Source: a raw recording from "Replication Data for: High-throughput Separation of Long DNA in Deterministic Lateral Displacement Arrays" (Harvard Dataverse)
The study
The authors pump stained, purified DNA through PDMS pillar arrays (deterministic lateral displacement), designed so that small particles follow the flow and larger ones are pushed sideways. They vary DNA length, concentration and flow speed. There are no cells or enzymes.

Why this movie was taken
It is one of a series at different pressures and lambda concentrations, imitating long DNA in a background of short fragments. Here lambda DNA (48.5 kbp, 3.7 µg/mL, the lowest concentration) is mixed with a 0.25-10 kbp ladder (100 µg/mL) in 1x TE with Pluronic, at 2000 mbar (about 17 mm/s in the gaps). The view is the outlet region, 10x widefield, 1.6 µm/pixel; pillar pitch about 18 µm, gaps 2.8 µm. The sample was fed in along one side, beside DNA-free buffer. Two panels show the same region simultaneously, not registered: left lambda (YOYO-1), right ladder (YOYO-3); sides and dyes are inferred, bleed-through uncorrected. Pillars are unstained. Flow is right to left (inferred). 220 consecutive frames, 51.7 ms apart, 50 ms exposure, 4.29-15.63 s of a 20 s recording; when flow started is unknown. Moving DNA is blurred and pattern motion may be aliased. Contrast is fixed per panel; brightness is not comparable between panels.

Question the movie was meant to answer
Where across the array width do the long and short DNA leave at this flow speed, and do their positions differ?

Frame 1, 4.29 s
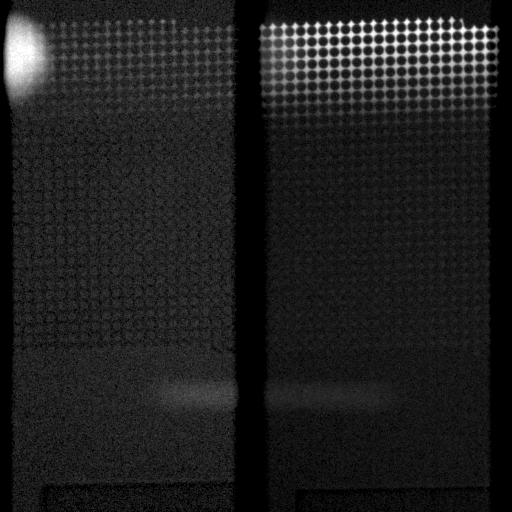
The system is stained DNA driven through a pillar array that sorts by size. Tilted pillar rows split the flow at every gap: short DNA should follow the fluid's zigzag and stay in its entry lane, while coils above a critical size are bumped row by row across the array. Lambda, unlike a bead, is a soft coil; at about 17 mm/s, shear in the 2.8 µm gaps probably stretches it, which could shrink its effective size or alter its path. The movie asks whether the rare lambda still leaves separately from the abundant ladder.

The ladder now fills the gaps of roughly the eight or nine rows nearest one side wall, fading over the last few, as expected for largely undisplaced short fragments. The array is therefore already loaded. Each exposure exceeds a molecule's transit across the view, so this is an averaged distribution of DNA, not single coils.

Lambda shows no distinct displaced lane. Its panel has only weak gap signal in the same rows, either lambda travelling with the ladder or ladder bleed-through. The intense patch at the downstream end beside that wall could be accumulated DNA, but its smooth outline ignores the pillars, so stray light is possible; I would not read it as the lambda outlet.

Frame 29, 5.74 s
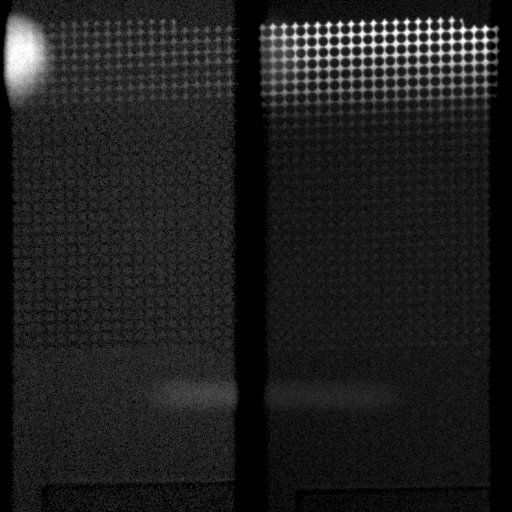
Lambda is probably travelling in the ladder's rows, because its faint signal varies from row to row while the ladder's inner rows stay steady. Whole stretches of a row strengthen together: outer rows at 5.01 s, an inner one at 5.48 s, a different one by 5.74 s. Spillover from the ladder should copy its stable inner profile, so this weakens pure bleed-through as the source.

The ladder's edge is not steady. Its outermost rows rise by about half at 4.7-4.9 s, when faint lambda also appears there, and a row near the edge does so at 5.53 s. Unsteady flow at the sample-buffer boundary would carry long and short DNA together like this. At this concentration and speed, roughly hundreds or more lambda molecules should pass each gap per exposure, so random arrivals of single coils are unlikely to explain the changes; uneven or entangled lambda may still add to them in the inner rows.

At 5.07 s a very faint streak crosses the buffer for one exposure, eight or nine rows from the far edge. It is probably a small displaced clump. There is no lasting sideways drift and no lambda lane.

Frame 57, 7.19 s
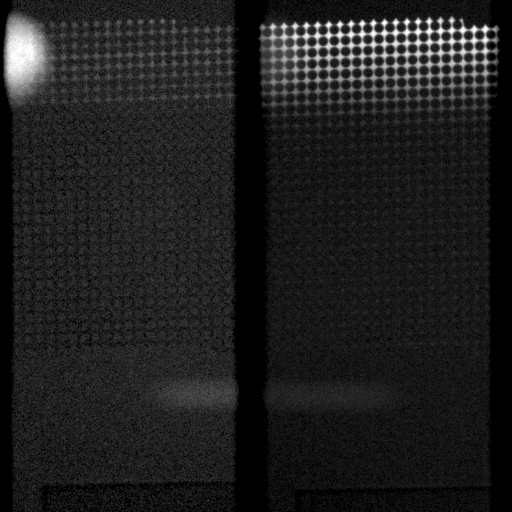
The boundary between sample and buffer briefly carries a concentrated filament of both long and short DNA. At 6.93 s one row at the outer edge of the stream lights up as a narrow line of gaps in lambda, and the ladder in the same row rises by about half; both are gone by 7.19 s. A brighter line one row further in did the same at 6.05 s, again with the ladder. Because both lengths share the line, by more than bleed-through should give, unsteady flow sharpening or shifting the boundary fits better than a packet of lambda alone. The line follows the tilted pillar row, but zigzagging DNA may stay between the same rows for many pillars, so this is no evidence of bumping.

A separate object does appear on the bumped side. It shows at the upstream end at 6.21 s and draws a faint streak across the view at 6.26 s, six or seven rows from the far edge and over a dozen rows beyond the ladder. It is probably a modest clump of lambda carried there by sustained bumping, though stained debris is possible. It is gone an exposure later, and no separate lambda lane forms.

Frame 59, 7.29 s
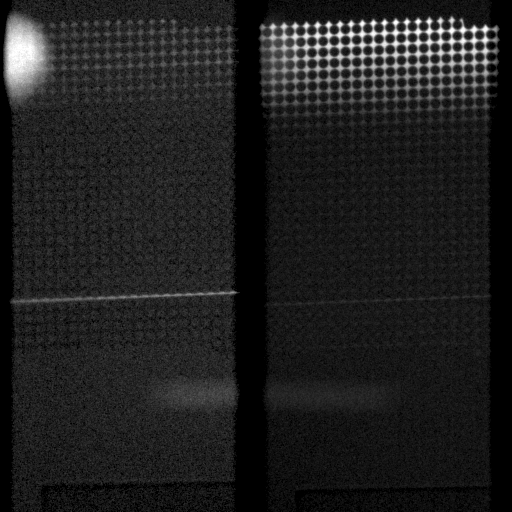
A large, strongly stained object, probably a clump of lambda DNA, crosses the view far outside the ladder stream. At 7.29 s a thin streak spans the full imaged length, about four or five rows from the far edge of the array and well over a dozen rows beyond the ladder. It was absent at 7.24 s, so the object passed within roughly one exposure, as expected at this speed. The streak outshines gaps that should pass many single coils per exposure, so one lambda molecule is an unlikely source.

Its path follows the tilted row without a visible step, about eight times brighter than the 6.26 s streak and two rows further out, which makes sustained bumping of large objects more convincing. The array therefore probably still displaces sufficiently large objects. The ladder panel shows a trace about a tenth as strong, little enough for bleed-through of the lambda dye alone, so it is no evidence of ladder fragments in the clump. Stained debris, or a contaminant entering with the buffer, remains possible. The ladder and most lambda signal stay in their original rows, so this is one event, not a lambda lane.

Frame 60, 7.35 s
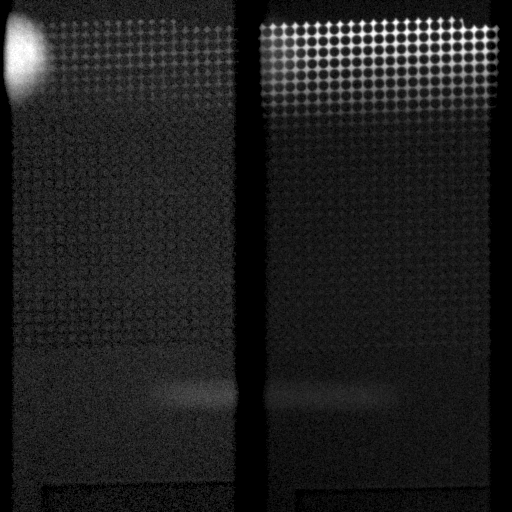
The displaced object has left the array, but a little DNA still follows it. Its streak is gone at 7.35 s, along with the counterpart in the ladder panel, so this was a single passage and not the start of a lambda lane. A much fainter, diffuse line, about a twentieth as bright, now lies about one row nearer the sample. Loose lambda shed or dragged along by the object would look like this; smaller separate clumps are possible. Nothing bright remains on the path, which argues against a strand snagged on pillars. Crossing roughly 0.36 mm within one exposure implies at least about 7 mm/s, compatible with the stated gap speed.

Lambda still shows its main signal in the ladder's rows. The gaps at its outer edge are a little clearer upstream, within the fluctuation already seen. The ladder's inner rows are unchanged, while one row at its edge has brightened by about a third over the mean since 7.24 s, when it was weaker than average. That is probably another boundary fluctuation, and a link with the passing object cannot be shown.

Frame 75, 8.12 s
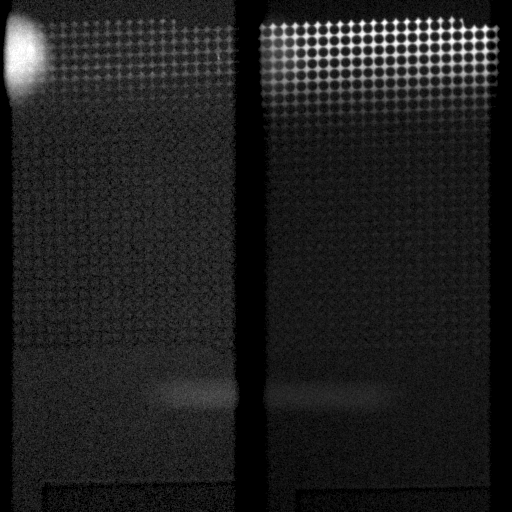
Long DNA now trickles along the bumped side of the array for about a quarter of a second. A faint line starts at 7.91 s, is clearest at 7.97-8.02 s on two neighbouring rows two to four rows from the far edge, and has nearly faded by 8.12 s. Because it lasts several exposures and appears as beads of signal in successive gaps, it is not one compact object crossing quickly; a stretched-out group of long molecules or shed strands fits better. The ladder panel shows no clear counterpart. A fainter trace two rows inside the 7.29 s path at 7.40 s may be the last DNA following that object.

The sample stream meanwhile swells outward. Around 7.60 s the ladder's outermost rows are about half again as strong as usual, and lambda's edge rows brighten too; both fall back by 8.02 s. Inside, lambda still arrives unevenly, with inner rows strongest again at 8.12 s, while the ladder's inner rows hold steady.

At 8.12 s a short, sharp bright mark appears between pillars near the upstream end of the lambda stream. Freely moving DNA would smear along the flow, so a strand or small clump briefly caught on a pillar is possible, as is a detector event.

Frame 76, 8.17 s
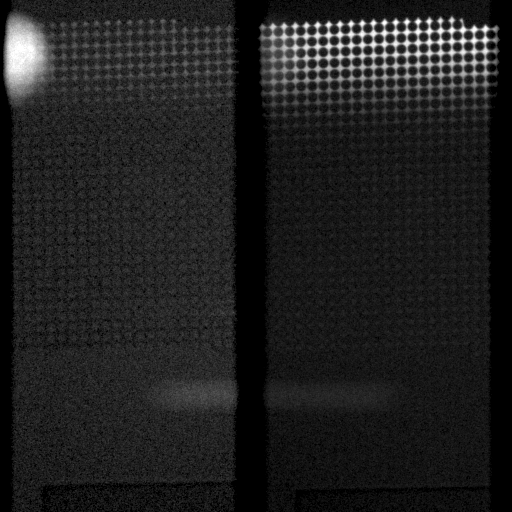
The short mark at the upstream end of the lambda stream is gone by 8.17 s, so nothing stayed snagged there. A strand or small clump held briefly by a pillar and then released would fit, but so would a single-frame detector event. With no trail leading away from the spot, the frames cannot choose between them.

On the bumped side, faint beads of signal now sit at the upstream end of the view, two or three rows from the far edge, where the line of 7.91-8.12 s had nearly faded. More long DNA is therefore probably arriving along the same outer rows, bumped as far as the array allows, though it is too weak to tell strands from a small clump.

Lambda is now spread more evenly over the ladder's rows, because the two inner rows that dominated at 8.12 s stand out less. The ladder's inner profile does not change. One frame of more even signal is within the earlier fluctuation and is not evidence of growing displacement.

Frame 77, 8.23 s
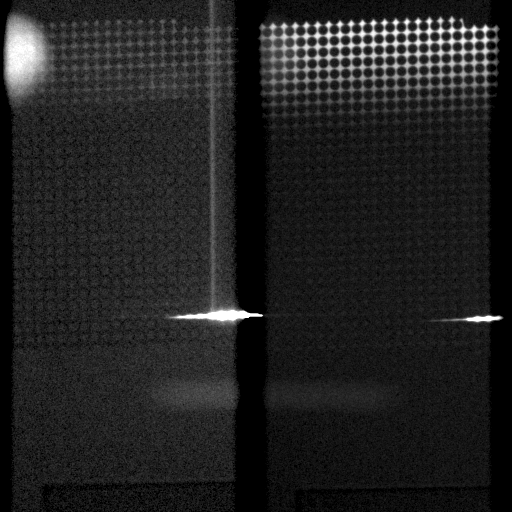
A far more intensely stained object, probably a large clump of lambda DNA, enters the bumped side of the array. At 8.23 s it marks the upstream quarter to third of the view, about three rows from the far edge and two rows outside the 7.29 s path. Only faint beads of signal marked this row at its upstream end at 8.17 s. The clump follows the faint DNA that ran along these rows from 7.91 s, so that DNA may be strands drawn out ahead of it. Repeated passage along this edge makes sustained bumping of very large objects more convincing, although debris or a contaminant in the buffer remains possible.

This streak stops partway across, tapering downstream into a faint, beaded tail, so the clump probably entered late in the exposure, or was slowed or briefly caught near the upstream end. The matching ladder-panel streak could be bleed-through or co-trapped fragments. The straight line crossing the rows is camera readout smear, not DNA, and a diffuse glow over lambda's outer rows appears with the clump and may be its stray light.

The ladder profile holds, and most lambda remains in its rows.

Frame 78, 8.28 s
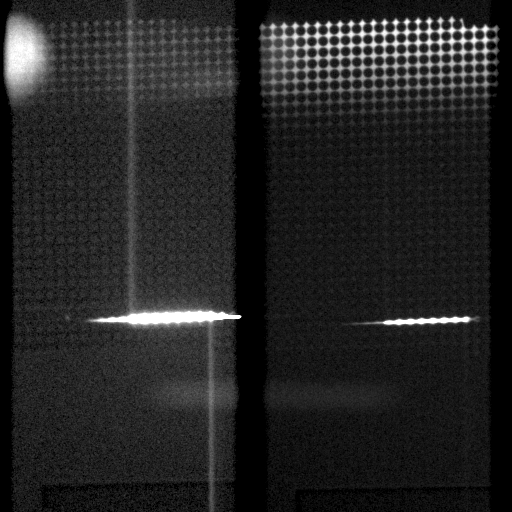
The clump keeps moving downstream along one tilted row, still near the far edge, so it was not stuck at 8.23 s. Readout smears marking its position at the start and end of this exposure lie about seven pillar pitches apart. That is roughly 2.5 mm/s, well below the 17 mm/s in the gaps and the 7.29 s object's minimum speed. Such a large body probably drags against the pillars or squeezes through the gaps. Its progress also supports the inferred flow direction.

A thin tip reaches about four pitches (70 µm) ahead of the main mass, as it did at 8.23 s. It is probably DNA drawn forward by faster fluid, and it exceeds a stretched single lambda molecule (about 20 µm), favouring many molecules. Stained debris is still possible, and the matching ladder-panel trace cannot exclude bleed-through.

The ladder profile is steady. The diffuse glow over lambda's outer rows is brighter than at 8.23 s and has shifted upstream, against the flow, as the clump moved downstream. It is therefore light from the clump reflected in the optics and not a pulse of lambda.

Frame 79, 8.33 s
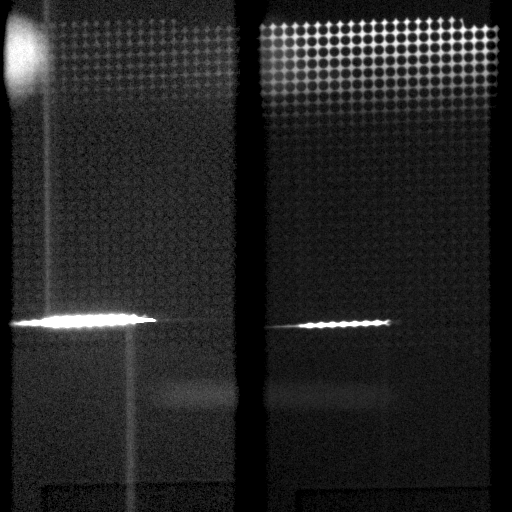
The clump travels on along the same tilted row at a nearly constant speed. The smear marking its start in this exposure sits where it ended the last one, and it covers another seven to eight pillar pitches, about 2.6 mm/s. It therefore creeps steadily instead of catching and releasing, probably because drag on the pillars balances the push of the faster fluid. It makes no visible sideways step, which fits sustained bumping.

Its rear end is now in view and also thins out, over roughly two pitches, while the tip reaches the downstream limit of the view. Allowing for travel, the body is roughly 65 µm long in its bright core and over 100 µm with its thin ends, as expected for a deformable tangle of many DNA molecules drawn out along the row, though fibrous debris could look similar. The very faint line behind it may be shed DNA or camera lag.

The stray glow from the clump has moved further upstream and off most of lambda's rows, and its reflection now falls on the ladder panel's downstream end, so neither change is a DNA pulse. The ladder's rows hold their position.

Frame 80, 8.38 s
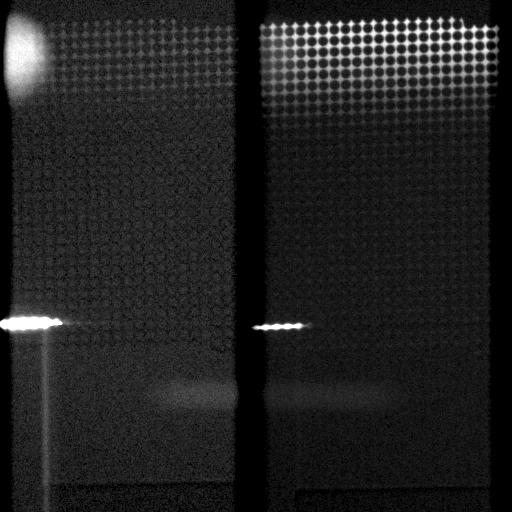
The clump is leaving the downstream end of the view on the same tilted row, having kept its pace and made no visible sideways step. Its starting smear lies where the last exposure ended. Its rear end has advanced about eight pillar pitches, so it still moves at roughly 2.5 to 3 mm/s. No end smear appears, as expected if the main mass passed out of view before readout. The clump thus stayed bumped along one row across the whole view, more slowly than the 7.29 s object, probably because its bulk rubs on many pillars at once.

The rear still tapers, and no bright fragment remains on the pillars, so little DNA was torn off. The very faint line behind it lies along its previous path, so camera lag remains as likely as shed strands.

Lambda and the ladder keep their shared rows, with no lambda lane in the buffer: displacement far from the sample is still seen only in brief passages, from faint groups of DNA up to this exceptional clump.

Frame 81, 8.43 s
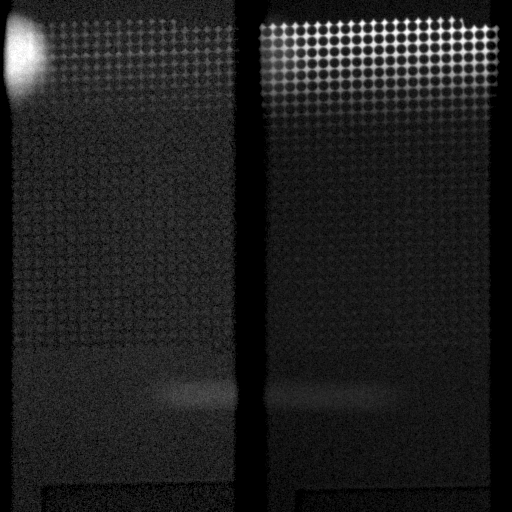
The large clump has passed out of the view, leaving no visible DNA along its bumped path. At 8.38 s its rear was only four or five pillar pitches from the downstream edge, so a steady creep of 2.5-3 mm/s would clear it before this exposure; it evidently did not stall or come apart there. The faint line behind it is gone too, which rules out lasting strands snagged on pillars. It cannot separate camera lag from loose DNA, since shed strands would be swept away within one frame at the stated flow speed.

Lambda still leaves within the ladder's rows. One inner row stands out more along much of the view and the outer rows are slightly clearer upstream, probably another uneven delivery and no larger than earlier fluctuations. The ladder's profile across the array is unchanged, so even this very large clump caused no visible lasting rerouting of the sample stream. No separate lambda lane follows it.

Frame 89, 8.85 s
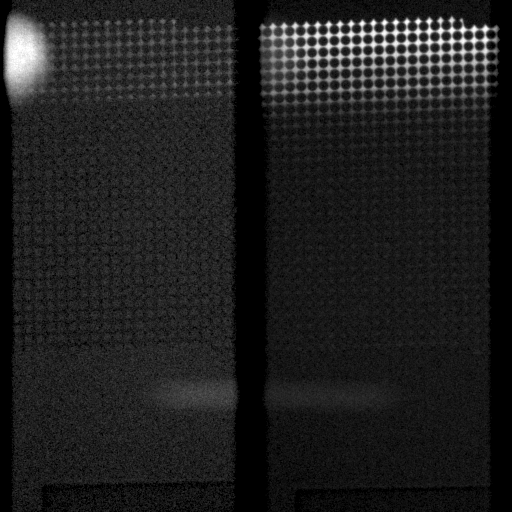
Lambda now strengthens toward the outer part of its stream. An inner row is strongest at 8.59 s, an outer row picks out upstream by 8.79 s, and by 8.85 s that row is nearly as strong as the best inner ones. Beyond it, the faint outermost row visible at 8.43 s has weakened, so the stream has a sharper shoulder but has not spread into the buffer.

The ladder changes with it: the same row rises from about 8.79 s and is a quarter above its mean at 8.85 s, so its fall toward the edge becomes more abrupt. A change shared by long and short DNA is better explained by the sample-buffer boundary shifting slightly or being less mixed, probably through unsteady flow, than by bumping of lambda alone. Bleed-through may add to the match.

No new clump crosses the buffer, and lambda still does not leave separately from the ladder.

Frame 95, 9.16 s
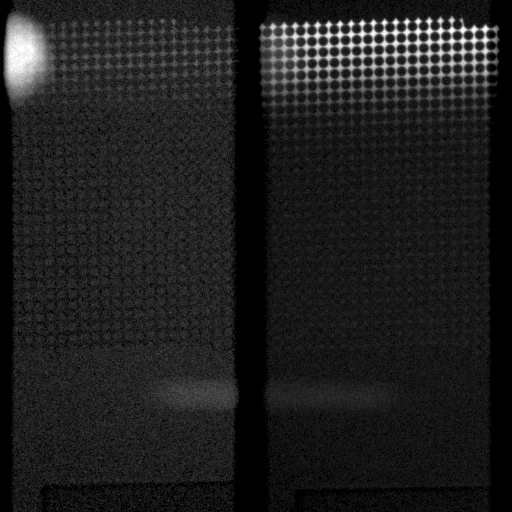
The DNA stream relaxes inward again, reversing the outward concentration of 8.85 s. The ladder's brightened outer row falls most of the way back within one exposure, by 8.90 s, and its sharp shoulder becomes a gradual fade. Lambda's outer row weakens more slowly; its signal is more even at 9.05 s, and by 9.16 s it peaks in inner rows two or three rows back toward the side wall.

Because long and short DNA retreat together, the sample-buffer boundary probably moves back and forth, and lambda's earlier outer position was not progressive bumping. Bleed-through could still exaggerate the agreement. Pressure fluctuations could shift the boundary, as could elastic stress from DNA stretched repeatedly between pillars. In other work, lambda at 400 µg/mL driven fast through pillar arrays develops waves and unsteady flow this way (PMC10603618); lambda here is about a hundredfold more dilute, so that mechanism is uncertain. One reversal cannot choose between these or give a period.

No clump crosses the buffer, and lambda still leaves in the ladder's rows.

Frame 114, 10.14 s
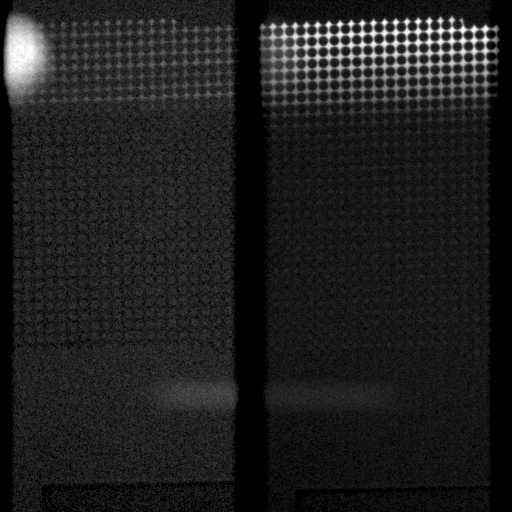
The DNA stream sharpens at its edge again, and lambda collects near its boundary with the buffer. Until 9.47 s, lambda is strongest in an inner row. At about 9.57 s the ladder briefly brightens by nearly half in a row near its edge. A lambda row nearer the edge stands out at 9.83 s, the rows even out at 9.99 s, and by 10.14 s the last clear row is among the strongest along most of the view. The ladder in that row rises by a third and falls away steeply beyond it, so a recurring shift or sharpening of the sample-buffer boundary remains the likeliest cause. The uneven path there gives no reliable period.

The ladder still declines toward this edge where lambda peaks, so simple bleed-through cannot explain the lambda maximum. Long DNA may be weakly displaced and gather at the boundary, or unsteady flow may concentrate it there.

No lambda lane separates into the buffer beyond.

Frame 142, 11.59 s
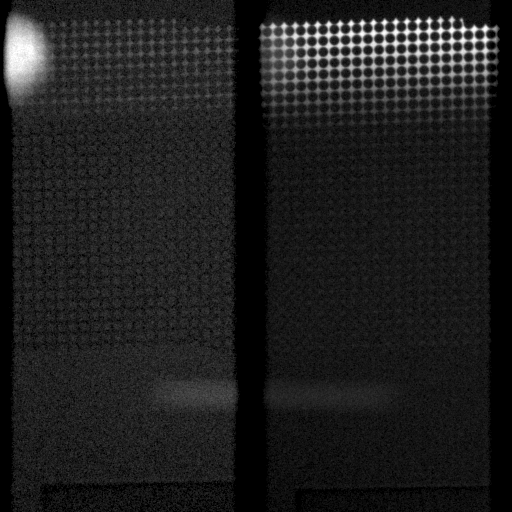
Lambda's enrichment at the buffer boundary comes and goes in short bursts. It weakens by 10.40 s but returns to the same edge row at 10.45-10.56 s, as strongly as at 10.14 s, and the ladder there rises by more than half. The strongest signal then moves among rows: one just inside the edge at 10.61 s, rows further in at 10.87 s, a more even spread with a clear outer row at 11.13 s, an inner row at 11.33 s. At 11.49 s a narrow line forms one row further out than at 10.14 s, again with the ladder. This back-and-forth within a few tenths of a second fits unsteady flow redistributing the stream better than steady bumping, which should hold lambda at the edge or carry it onward. Still, the repeated return to the outer rows leaves room for slight displacement.

By 11.59 s the edge is softer than at 10.14 s. The ladder's formerly bright edge row has dimmed, its outermost rows are stronger, and lambda shows a faint row just beyond its clear one. The boundary therefore probably alternates between sharp and spread states. Pressure fluctuations or elastic stress from stretched DNA remain possible causes.

No lambda lane has formed in the buffer, and no clump is visible there.

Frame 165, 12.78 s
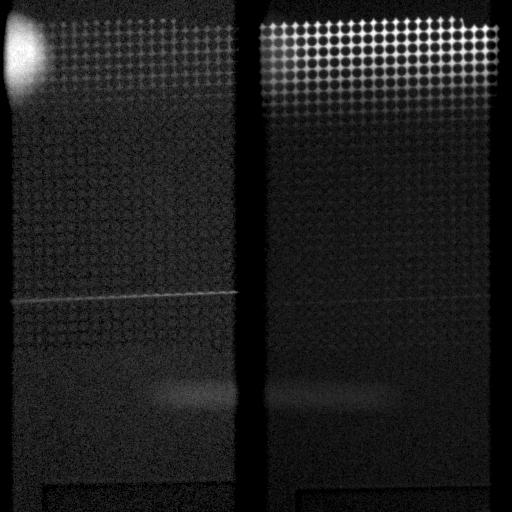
The sample stream makes a strong outward swing before another displaced object crosses the buffer. At 11.7-11.8 s the ladder's faintest outer rows more than double and lambda appears there weakly. By 11.85-11.90 s both draw a narrow line one row outside lambda's usual edge, with the ladder nearly twice its mean there. It is gone by 12.01 s, when a row further in is clear, and from 12.37 s the outer rows of both are weak. Long and short DNA move together, so the boundary shifted.

At 12.78 s a large, stained object, probably a clump or entangled group of lambda DNA, travels along the bumped side of the array. A thin streak spans the imaged length, four or five rows from the far edge, where none was visible an exposure earlier. It lies on the 7.29 s path and follows the tilted row without a visible step, so repeated arrival here strengthens the case for sustained bumping of rare large objects. If one compact clump drew it within this exposure, it moved at about 7 mm/s or more, faster than the 8.23 s clump; a long or snagged strand could look similar. The ladder trace is weak enough for bleed-through alone, and debris remains possible.

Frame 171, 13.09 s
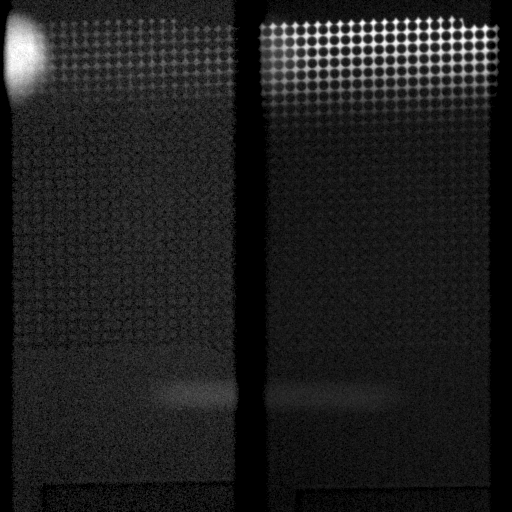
The displaced object of 12.78 s has left the array, and its path through the buffer is empty again by 12.83 s, along with the faint ladder-panel counterpart. This argues against the snagged or long, slow strand I left open at 12.78 s, because either would still mark part of the row in the next exposure. A compact clump crossing quickly fits better, moving more like the 7.29 s object than the creeping 8.23 s one. Whether it was lambda or stained debris remains open.

In the sample stream, lambda still shifts its weight between rows. An inner row is clearest at 12.99-13.04 s and remains so at 13.09 s, when one row nearer the edge is a little clearer upstream. The ladder's outermost rows stay well below their average throughout, so the stream is narrow here and nothing suggests progressive bumping. Lambda still leaves with the ladder, and only rare passages appear on the bumped side.

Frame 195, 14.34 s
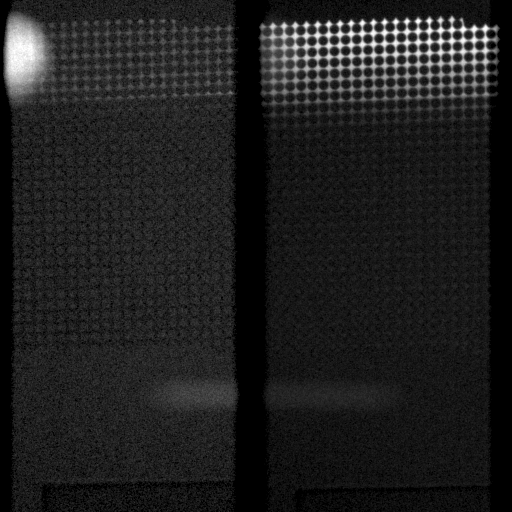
The DNA stream sharpens at the buffer boundary once more, and lambda again gathers there. Lambda's outer row shows as a faint line at 13.51 s and is softer by 13.71 s. At 13.87-13.97 s a row about two further in lights up along most of the view, and by 14.34 s the last clear row stands out as a line, mainly upstream. The ladder in that row rises by half and falls away steeply beyond it, so unsteady movement or sharpening of the sample-buffer boundary remains the likeliest cause. The repeated edge line, where the ladder is declining, keeps slight displacement of lambda possible.

At 13.87-13.97 s a faint, narrow line also appears one or two rows beyond lambda's usual edge, and is gone by 14.13 s. The ladder in that row rises by up to four fifths at the same time, more than lambda bleed-through should give, so this is probably a filament of mixed sample carried outward by the unsteady flow and not displaced long DNA. It does not grow into a lane, and no clump is visible in the wider buffer, so lambda still leaves largely with the ladder.

